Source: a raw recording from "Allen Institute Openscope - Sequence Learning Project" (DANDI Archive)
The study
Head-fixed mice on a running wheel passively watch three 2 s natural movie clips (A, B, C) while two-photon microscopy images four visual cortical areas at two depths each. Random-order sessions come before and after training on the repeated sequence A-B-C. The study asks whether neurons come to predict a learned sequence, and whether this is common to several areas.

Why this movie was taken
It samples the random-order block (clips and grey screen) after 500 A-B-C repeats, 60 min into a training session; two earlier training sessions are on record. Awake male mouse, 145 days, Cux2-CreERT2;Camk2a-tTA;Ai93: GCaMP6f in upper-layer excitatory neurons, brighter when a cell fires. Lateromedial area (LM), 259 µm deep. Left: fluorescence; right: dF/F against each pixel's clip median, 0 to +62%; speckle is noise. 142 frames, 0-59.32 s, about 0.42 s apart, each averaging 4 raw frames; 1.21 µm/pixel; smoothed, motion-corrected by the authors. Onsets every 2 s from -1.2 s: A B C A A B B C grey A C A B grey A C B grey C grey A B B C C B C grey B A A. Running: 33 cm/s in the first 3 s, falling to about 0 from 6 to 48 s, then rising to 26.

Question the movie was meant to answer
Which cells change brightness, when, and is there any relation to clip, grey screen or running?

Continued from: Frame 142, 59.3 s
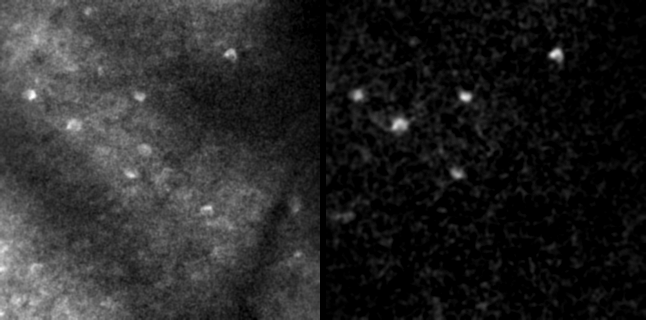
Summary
These upper-layer excitatory LM neurons brighten as spikes admit calcium to GCaMP6f, then dim as calcium is cleared, so each frame reports recent firing. Activity stayed sparse and passed between changing neurons, usually a handful per frame. During fast running, a top-edge neuron, already active before C, fired a branching burst at 3.4 s; by 3.8 s the branches had mostly faded while its soma stayed loaded. The same cell fired strongly again at rest, at 14.3 and 19.4 s. A left-edge neuron burst at 9.7 and 11.4 s, scattered cells fired in grey at 16.4 s, and the bright-ring neuron right of centre fired from 18.1 s onward in several contexts, including grey (34.1 s). A central neuron fired in C at 29.4 s and in B at 31.6 s. Near-silence at 42.5-44.2 s ended with two cells bursting at 44.6 s, just before C. A broader group fired at 48.4 s as rest ended, followed by near-silence at 50.1 s and a trio at 51.3 s. Single-cell bursts continued to 59.3 s during running.

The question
The movie answers it partly. It shows clearly which cells brighten and when, but no soma is tied to a clip or grey beyond what shuffled stimulus labels give. The top-edge burster fired in the first three Cs (3.4, 14.3, 19.4 s), but began before the first, also fired in A (17.2 s) and missed the last five. The left-edge neuron burst in two Bs (9.7, 11.4 s) but not at 31.6, 41.7 or 55.5 s. An upper left-edge-field cell fired late in three As (18.5, 22.7, 58.1 s) but missed others and also fired in B. Grey did not silence LM (16.4, 34.1, 53.4 s), nor did rest. About six somata were active per frame in the opening run (to 5.5 s), three at rest and four in the final run; with only two running periods this hints at a modest effect, and running onset itself recruited few cells (50.1 s).

The whole field did brighten after all nine B onsets, at rest too, by 1-6%. This is not safe evidence of neuropil tuning: its clip-locked part adds nearly the same amount to dim and bright tissue, and a similar time course appears in this mouse's anteromedial area, where grey is flat, and in another mouse's LM. Stray screen light is the likeliest cause. Learned prediction cannot be judged without a pre-training comparison.

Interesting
First, somatic and dendritic signals can separate. The bright-ring neuron's dendrites lit at 18.1, 21.5, 32.8 and 34.1 s, but were dark at 33.2-33.7 s while its soma stayed saturated. Branches probably mark fresh dense bursts, while the soma holds calcium longer. Confidence is moderate, because the display clips amplitude and focus could vary. Fast volumetric imaging with a calcium-insensitive label would test this.

Second, the same neuron outlasted clip B, saturated from 32.8 to 35.3 s, and its relit dendrites at 34.1-34.5 s show renewed firing during grey. This could be recurrent activity or a stimulus-off response. Renewed firing is fairly certain, its cause is not. Repeated B-to-grey trials with cell-attached recording would test it.

Third, small groups sometimes fired together (16.4, 31.6, 48.4, 51.3 s), at rest and in running, in clips and grey. Shared input or arousal could synchronise them, or chance. Confidence is low. Pupil tracking, shuffled-time statistics and many running onsets would test it.

